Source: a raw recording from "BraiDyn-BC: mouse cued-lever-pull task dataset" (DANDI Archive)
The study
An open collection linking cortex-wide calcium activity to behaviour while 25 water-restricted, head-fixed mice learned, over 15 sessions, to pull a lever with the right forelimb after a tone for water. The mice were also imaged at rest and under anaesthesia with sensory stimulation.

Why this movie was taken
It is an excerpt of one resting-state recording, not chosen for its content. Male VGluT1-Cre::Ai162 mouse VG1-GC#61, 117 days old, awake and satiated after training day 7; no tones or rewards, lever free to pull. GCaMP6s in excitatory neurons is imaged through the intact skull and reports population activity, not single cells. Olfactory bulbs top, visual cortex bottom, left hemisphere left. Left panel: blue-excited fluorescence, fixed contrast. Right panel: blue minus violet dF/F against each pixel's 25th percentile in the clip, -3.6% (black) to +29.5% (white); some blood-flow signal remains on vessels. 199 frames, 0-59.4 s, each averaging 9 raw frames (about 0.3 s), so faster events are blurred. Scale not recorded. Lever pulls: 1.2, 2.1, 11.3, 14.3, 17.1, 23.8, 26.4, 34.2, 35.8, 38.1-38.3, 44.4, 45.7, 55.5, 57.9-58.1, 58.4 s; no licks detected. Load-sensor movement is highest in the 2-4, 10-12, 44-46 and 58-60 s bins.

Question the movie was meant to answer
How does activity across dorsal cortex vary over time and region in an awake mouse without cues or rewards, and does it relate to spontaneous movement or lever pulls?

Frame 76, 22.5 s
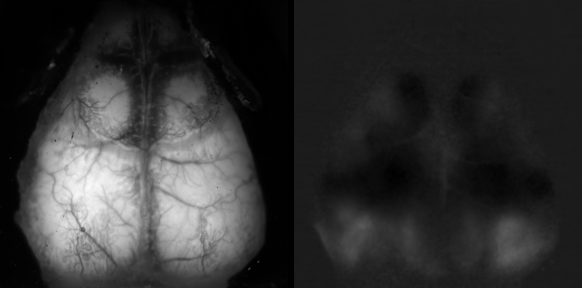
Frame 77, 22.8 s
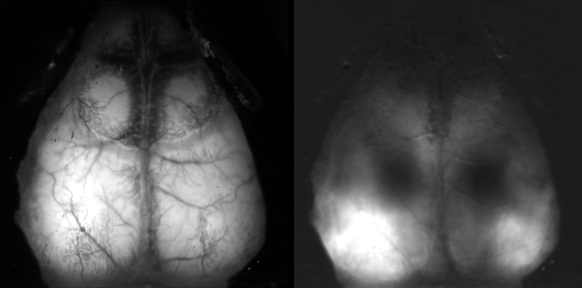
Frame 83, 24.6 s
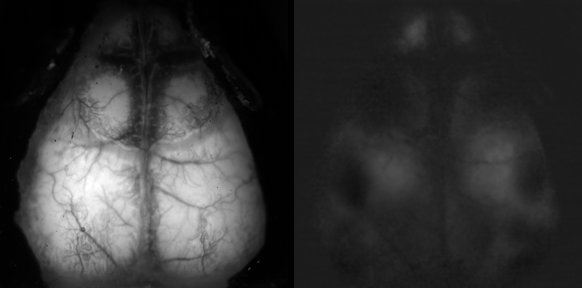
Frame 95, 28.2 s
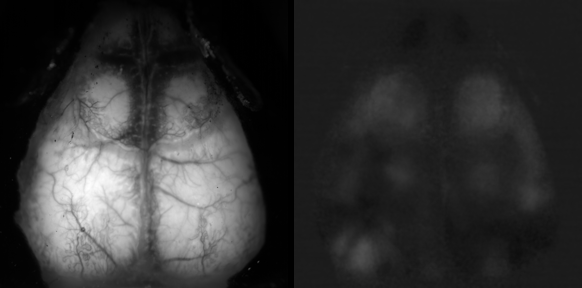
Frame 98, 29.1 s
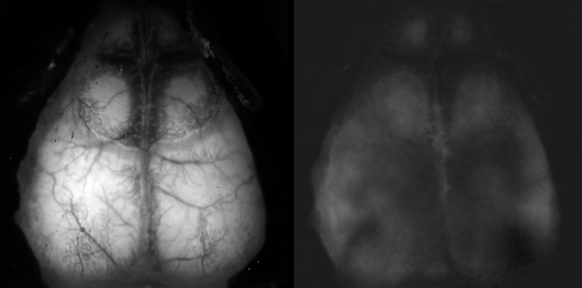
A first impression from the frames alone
Large visual bursts without pulls use a fixed map but a changeable leading hemisphere, and one side can fire alone. Seen: visual cortex rises within one or two 0.3 s steps to near the top of the range at 22.8, 42.9, 46.8 and 50.1 s and fades in place. The left leads at 42.6, 46.5 and 48.6 s and the right at 49.8 s. The left fires nearly alone at 21.3 s and the right alone at 10.2 s. The nearly alone left event is followed 1.5 s later by the left-dominated 22.8 s burst. Inference: either visual cortex can ignite and then usually, but not always, recruit the other. One global arousal signal does not predict this. Separate thalamic inputs, gaze direction choosing the leading side, callosal spread or abnormal synchrony would all fit. From other work, epileptiform events in GCaMP6 lines usually spare visual cortex, which fits poorly.

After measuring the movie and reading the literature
Resting visual cortex sometimes bursts on one side
In one minute of imaging a resting mouse in darkness, the visual areas of both brain halves usually burst together, but three times only one side did; weaker two-sidedness of outer visual cortex is already published, and the cause cannot be told from this movie.

What could not be tested comes first. The movie averages nine raw frames, so onset lags below 0.3 s are lost, and no eye video, electrophysiology or silencing was available. Every cause is therefore open.

What is seen: visual cortex of this resting mouse made 15 rises of at least 8% in one minute, mostly on both sides. Strict one-sided bursts number three here (right at 10.2 and 17.1 s, left at 21.3 s) and three more in 2 of 5 other movies, so 3 of 6 movies and 2 of 4 mice. The same detector found none in limb or frontal motor cortex in any movie. In the two named solos no posterior pixel of the other side exceeded 8%. The count varies with cut-offs, from 1 to 8 in the main movie.

Lopsided onsets are clear for three of the four cited bursts, with left first at 42.6 and 48.6 s and right first at 49.8 s. The fourth is weak. The map is shared by the four named bursts (mean r 0.83) but not by all (minimum 0.04). Separation from lever pulls is not robust: p ranges from 0.02 to 0.23 with the window.

Could processing have produced it? Averaging could turn two successive events into an apparent lead. Clipping hides the true height of three burst peaks but touches no solo frame. Uncorrected blue shows the same events, and implied violet is small. The excerpt is one minute, so rates and side preference cannot be generalised.

Results against a simple account: in the main movie 5 of 7 lopsided frames were followed by the other side within 0.6 s, against a base rate of 0.25, which fits recruitment as well as overlap; elsewhere it was 1 of 4. Regression showed no directed influence in the main movie (p=0.84), and tiny effects above null in other6 and other3. Frontal activity did not separate solo from shared bursts. Symmetry was clearly lowest in lateral visual cortex in only 2 of 6 movies.

The best reading, about 55%, is mostly two-sided quiet-state activity plus a more independent lateral visual component. The nearest paper opened, PMC6510533, reports mostly bilateral ongoing activity that is weaker in monocular V1. What remains as new is the individual one-sided burst in a resting mouse in darkness. Saccade input, interictal-like synchrony and callosal recruitment stay possible. Data at 30 Hz with the eye video, over many sessions, would decide.

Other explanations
1. One hemisphere ignites and recruits the other (about 17%). For: 5 of 7 lopsided main frames were followed by the other side within 0.6 s against 0.25 base. Against: 1 of 4 in other movies; no lead beyond shift null in main; symmetric lag; the right solos at 10.2 and 17.1 s recruit no strong left burst. Not separable at 0.3 s.
2. Saccade or eye-position input (about 13%, solo events rather than all bursts). For: V1 has non-visual, direction-selective saccade responses after retinal TTX (PMC9534749). Against: about 3.1 head-fixed saccades per min there versus 15 bursts in this minute. Imaging was in darkness; leaked excitation light not excluded. Untested.
3. Interictal-like synchrony (about 13%). For: >10%, brief, about 0.25 per s, in the published range (PMC5604087). Against: those events are largest anterolaterally and nearly always symmetric; the dataset paper reports none in its animals. Untested.
4. Blood flow, motion, lighting, display (<2%). Checks.
5. One global arousal signal: cannot by itself produce the one-sided frames; may drive the bilateral part.

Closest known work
PMC6510533 (opened; nearest): ongoing widefield activity in awake mice is mostly bilateral, less so in monocular V1, in voltage and calcium. Same: visual cortex can be less symmetric than medial and motor areas. Differs: averaged correlations in a head-fixed visual task and passive viewing. Left as new: single one-sided, area-filling bursts in a resting mouse in darkness, 6 events in 3 of 6 movies, and lopsided onsets of either side in one movie.
PMC5604087 (opened): GCaMP6 interictal-like events; similar size and rate, but anterolateral and nearly always symmetric.
PMC9534749 (opened): non-visual saccade responses in V1; units in one hemisphere.
PMC10506534 (opened): saccade responses across visual areas, including grey screen; left hemisphere only.
PMC5550430 (abstract only): induced focal V1 seizures.
PMC8253780 (abstract only): interhemispheric correlation in barrel cortex falls during whisking.

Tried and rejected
M2 recruitment as the switch between solo and bilateral: rho -0.30, p=0.27 in main; bilateral bursts with little M2 in other6 and other4. It was suggestive in other3 (weaker side vs M2 rho 0.62, p=0.013) and other5 (|LI| rho -0.82, p=0.023), uncorrected.
Fixed leader: symmetric cross-correlation.
Left lead at 46.5 s: weak after scaling, and that scaling uses a clipped peak.
One map for all bursts: 40.5 s differs.
Avoidance of pulls: depends on window, p=0.02-0.23; movement bins only p=0.046.
Directed recruitment by regression: not above null in main; tiny in other6 and other3.
Ripple and 3-5 Hz oscillation leads searched, not testable here.

